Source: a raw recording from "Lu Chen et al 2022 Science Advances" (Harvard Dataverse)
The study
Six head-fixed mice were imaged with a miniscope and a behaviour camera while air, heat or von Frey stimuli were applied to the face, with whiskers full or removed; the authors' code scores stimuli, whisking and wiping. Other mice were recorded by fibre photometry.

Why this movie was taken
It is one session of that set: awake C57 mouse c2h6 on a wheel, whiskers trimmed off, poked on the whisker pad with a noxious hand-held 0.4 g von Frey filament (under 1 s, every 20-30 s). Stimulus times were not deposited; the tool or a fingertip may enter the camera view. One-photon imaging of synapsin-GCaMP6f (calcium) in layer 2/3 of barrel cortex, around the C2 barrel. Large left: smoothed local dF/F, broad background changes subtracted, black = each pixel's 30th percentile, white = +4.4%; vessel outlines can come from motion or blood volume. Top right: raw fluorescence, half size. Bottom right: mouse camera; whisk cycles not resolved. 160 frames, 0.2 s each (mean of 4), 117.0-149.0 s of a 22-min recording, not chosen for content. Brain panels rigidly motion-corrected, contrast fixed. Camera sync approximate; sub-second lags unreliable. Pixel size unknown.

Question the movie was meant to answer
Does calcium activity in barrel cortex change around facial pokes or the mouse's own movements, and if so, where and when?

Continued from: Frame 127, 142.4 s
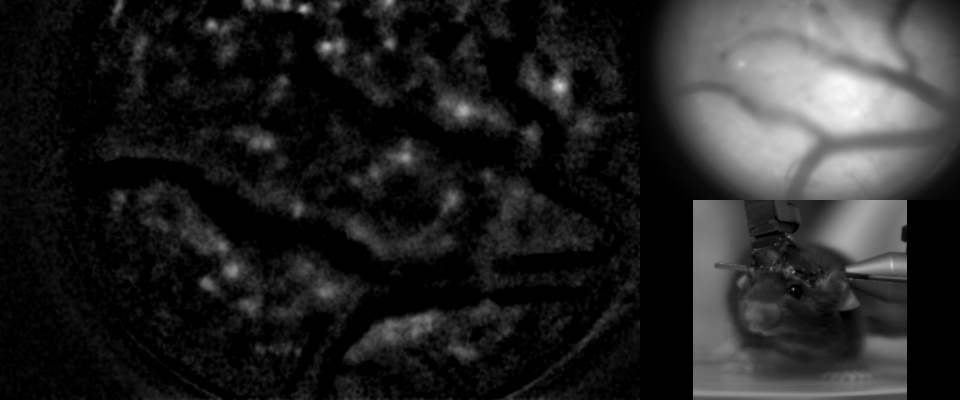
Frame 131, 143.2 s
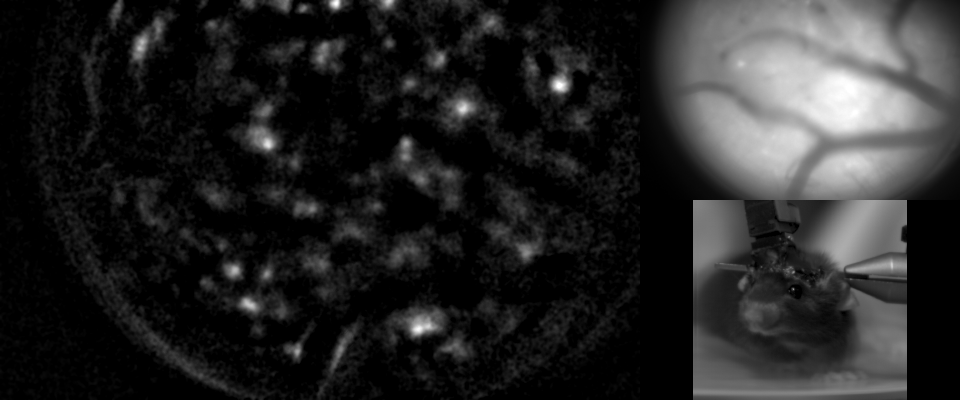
Layer 2/3 brightens across the whole field 1 to 1.6 s after the second likely poke. Raw tissue fluorescence climbs about 4% between 142.4 and 143.0 s, reaching roughly 3% above its level before the vessels dilated. It arrives in patches, around the side vessel first, then across the lower vessel and below its branch by 142.8 s, then through the centre. Patches that size, away from vessel outlines, suggest groups of neurons and their neuropil becoming active together. The branch narrows back to about its usual width meanwhile, so returning light transmission accounts for part of the rise.

The two cells beside the upper and side vessels stay bright and in place while those vessels' dark outlines fade, which favours spiking. Across the lower vessel, one neuron strengthens from 142.6 s beside an already active one. Between the vessels, another builds from 142.8 s and is strongest at 143.2 s. More cells rise at once than usual (16 of 224 tracked spots, against a typical 10).

The rise is slower than a direct touch response should be, and it accompanies stepping and a trunk swing to the opposite side, without a wipe or tool in view. Locomotor or arousal input is a plausible drive, alone or triggered by the poke. The glow below the branch narrows to compact spots that also brighten in raw fluorescence, so active cells are likely there.

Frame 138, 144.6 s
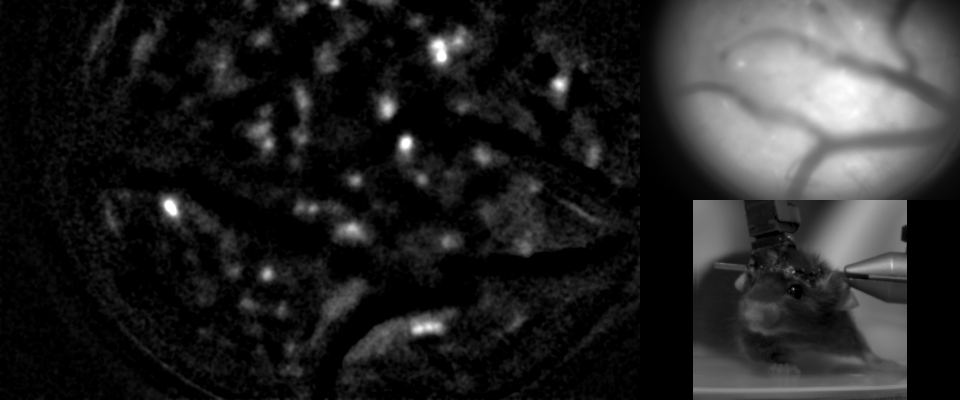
Layer 2/3 firing passes to a new set of neurons 2 to 3 s after the second likely poke, as the broad brightening subsides. Just below the upper vessel, one neuron climbs from 143.4 s and stays strong from 144.0 s. Beyond that vessel, another builds from 143.6 s into a bright close pair, and a cell beside the vessel rises from 144.0 s. The early candidate responder just beyond the upper vessel fades, while the neuron near the side vessel stays bright until about 144 s and only then starts to weaken. This handover favours movement-related or ongoing firing over a direct touch response, though slow nociceptive effects remain possible.

The mouse stretches its trunk at 143.6 s, plants a forepaw and keeps stepping, without wiping. The lower vessel and its branch darken again as they dilate, the branch reaching about 9% above its usual width by 144.4 to 144.6 s, some 3 s after the poke; renewed movement could drive this as well as the poke. Across the lower vessel, a compact spot keeps brightening after the surrounding flank stops, so spiking probably contributes. Below the branch, the compact signal becomes a short row of spots that outshine the vessel's flank, probably several active cells.

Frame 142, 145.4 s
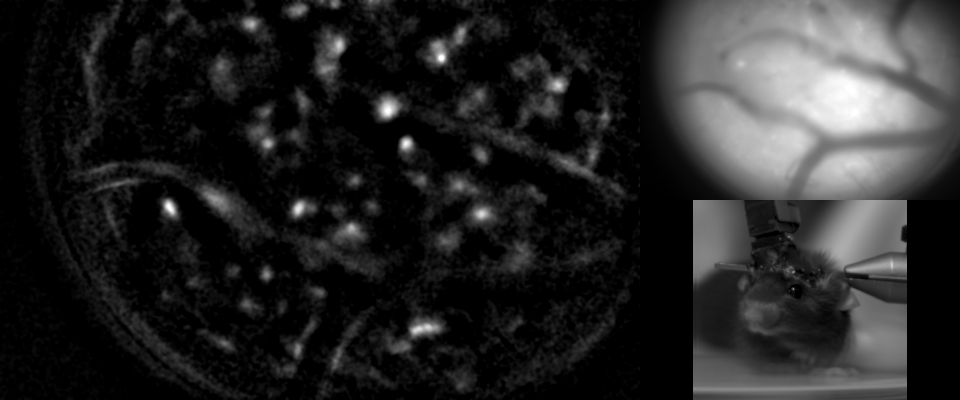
Layer 2/3 firing continues its handover between individual neurons 3 to 4 s after the second likely poke, while raw fluorescence of the whole field climbs again by about 2%. Between the large vessels, one neuron is barely distinct at 144.8 s and climbs steadily to become strong by 145.4 s, as a weaker neighbour emerges from 145.2 s. Another, beside the lower vessel, also strengthens. The bright pair beyond the upper vessel dims progressively, while the cell beside that vessel holds, suggesting continued spiking.

The mouse draws its outstretched forepaw in and pulls its trunk compact, with no wipe or tool in view, so locomotor or arousal input is a plausible drive, as is ongoing activity.

The lower vessel and its branch lose their dark outlines by 145.2 s because the branch narrows from about 9% above its usual width to normal by 145.4 s. Less blood in the light path probably accounts for part of the field-wide brightening. Below the branch, the flank glow vanishes but the row of spots persists, which supports active cells there.

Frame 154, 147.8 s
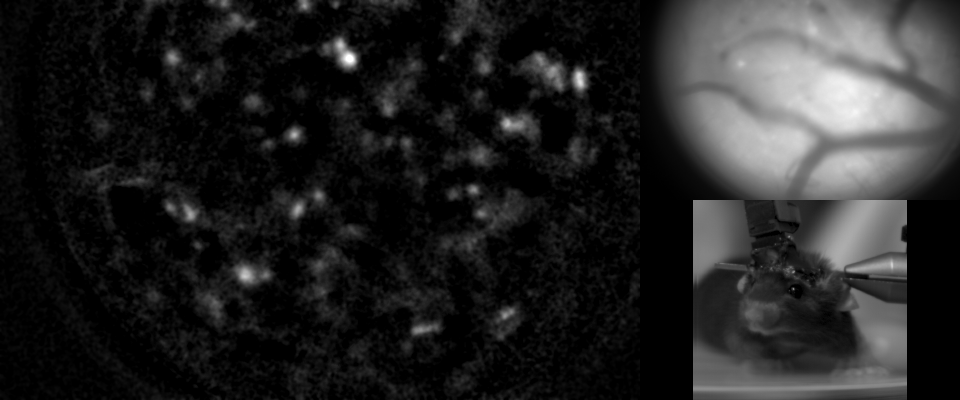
Layer 2/3 firing keeps passing between neighbouring neurons 4 to 6 s after the second likely poke, favouring ongoing or movement-related activity over direct touch. Between the large vessels, a close pair brightens beside an active cell by 146.2 s, then all three fade. The neuron that had held its brightness beside the upper vessel declines too. Beyond that vessel, activity shifts within another pair: one cell leads at 146.2 s, and its neighbour dominates from 147.0 s, suggesting separate spike bursts.

Across the lower vessel, the brightest neuron dims as a neighbour emerges by 147.0 s, while another cell builds from 147.4 s.

The mouse alternately stretches and gathers its trunk, without a tool in view or clear wipe, so locomotor or arousal input could contribute. Raw fluorescence of the field falls nearly 4% from its peak at 145.8 s to 147.8 s, so the broad component is subsiding too. Most vessel outlines fade by 147.8 s as the lower vessel's branch, slightly narrow at 147.0 s, returns to its usual width; the spot that appears then where the upper and side vessels meet is less certain.

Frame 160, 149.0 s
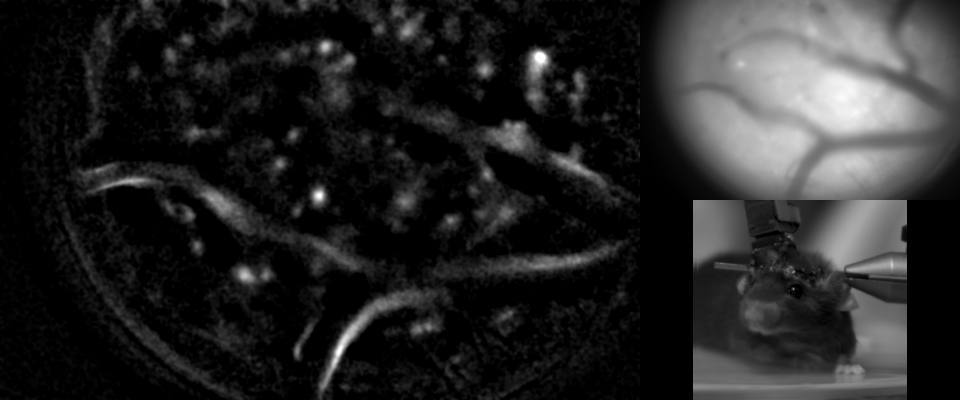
Layer 2/3 firing passes between individual neurons again, 6 to 7 s after the second likely poke, with no tool or clear wipe in view. Beyond the upper vessel, one neuron rises from 148.0 s, peaks by 148.4 to 148.6 s and dims while vessel outlines keep sharpening, so a spike burst explains it better than vessel contrast. A cell beside the side vessel climbs until 148.8 s and stays bright; the glow trailing from it is probably vessel flank. In the pair whose lead had switched, both cells now decline while a third cell close by rises from 148.2 s and overtakes them by 148.6 s. Between the vessels another pair's lead switches, with one cell strongest at 149.0 s.

The mouse steps and gathers its trunk as the lower vessel and its branch turn bright, the branch narrowing to about 5% below its usual width. The doubtful spot at the upper vessel's junction broadens into a bright flank, so it remains uncertain.

Across this segment, scattered cells changed throughout movement. Each likely poke was followed by broad tissue brightening, within about 0.6 s after the first and 1.5 s after the second, but similar brightening also came without a poke, and the branch repeatedly dilated.

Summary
Trigeminal, brainstem and thalamic pathways carry whisker-pad touch and noxious signals to barrel cortex, where layer 2/3 also receives movement and arousal-related input. Spiking admits calcium, so GCaMP6f brightens and then decays over hundreds of milliseconds. Throughout 117-149 s, small sets of neurons took turns being active, typically for about one to four seconds, while the mouse often stepped and shifted its trunk. Turnover began before the first filament arrived. A likely poke bowed the filament at 121.2-121.4 s. Raw tissue fluorescence rose nearly 4% to a peak at 121.8 s, with an 8% jump in one patch at the upper margin, and a burst of cell recruitment followed at about 122.8-123.6 s. Ongoing turnover continued, including a loose group around the upper vessel at 134.5-138.3 s with no tool in view. After a second likely poke at 141.6 s, tissue near the side vessel brightened by 142.2 s and the whole field by 143.0-143.2 s, to about 3% above its level at 140.7 s. The lower vessel's branch dilated repeatedly (peaks near 125, 129.6, 142 and 144.5 s, up to 17%), while the brain barely shifted sideways.

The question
The movie answers this partly. Activity in scattered neurons changes all the time, in poke-free periods too. The local activity map subtracts broad changes, so population responses must be sought in raw fluorescence. There, both likely pokes were followed by field-wide, patchy brightening: within about 0.6 s across the field and at the upper margin after the first, and within 0.6 s near the side vessel and 1.5 s elsewhere after the second. The two largest bouts of cell recruitment also came about 1 to 2 s after the pokes (20-21 of 224 tracked spots rising, against a typical 10). In four companion sessions from three other mice, six of eight apparent pokes were followed by a field-wide rise of 4-10% within 1.4 s. A poke-related response is therefore likely, but not specific: a 4% rise came without a tool at 133.3-134.5 s, and the mouse moved around both pokes. Blood absorption also alters fluorescence, by amounts that can rival sensor signals (PMC12119086), and part of the second rise is recovery from a dilation-linked dip. Running alone raises layer 2/3 activity in barrel cortex (PMC6565743). Two pokes, approximate synchrony and unresolved whisking cannot separate touch, pain and movement.

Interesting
1. Close neighbours took turns: in one pair the lead switched by 147.0 s, and a third cell beside them led by 148.6 s. This could reflect local inhibition, different inputs or chance; fairly sure of the sequence, unsure of the cause. Cell-resolved two-photon imaging with shuffled controls, then interneuron silencing, would test it.

2. The lower vessel's branch began widening after about 140 s, before the handle advanced at 141.4 s, and peaked near 142 s. It followed a trunk swing at 139.1-139.3 s and the filament's arrival at the face. Movement, arousal or light touch may have driven it; the dilation is clear, anticipation of the poke is speculative. Sham approaches during rest and running, with vessel diameters and a calcium-independent reference channel, would separate these.

3. The two pokes lit different places first: the upper margin after the first, the side-vessel region after the second. The filament may have touched different parts of the pad, or the animal's movements differed; low confidence from two trials. Filming contact position at high speed over many pokes and mapping each onto the barrel field would test this.

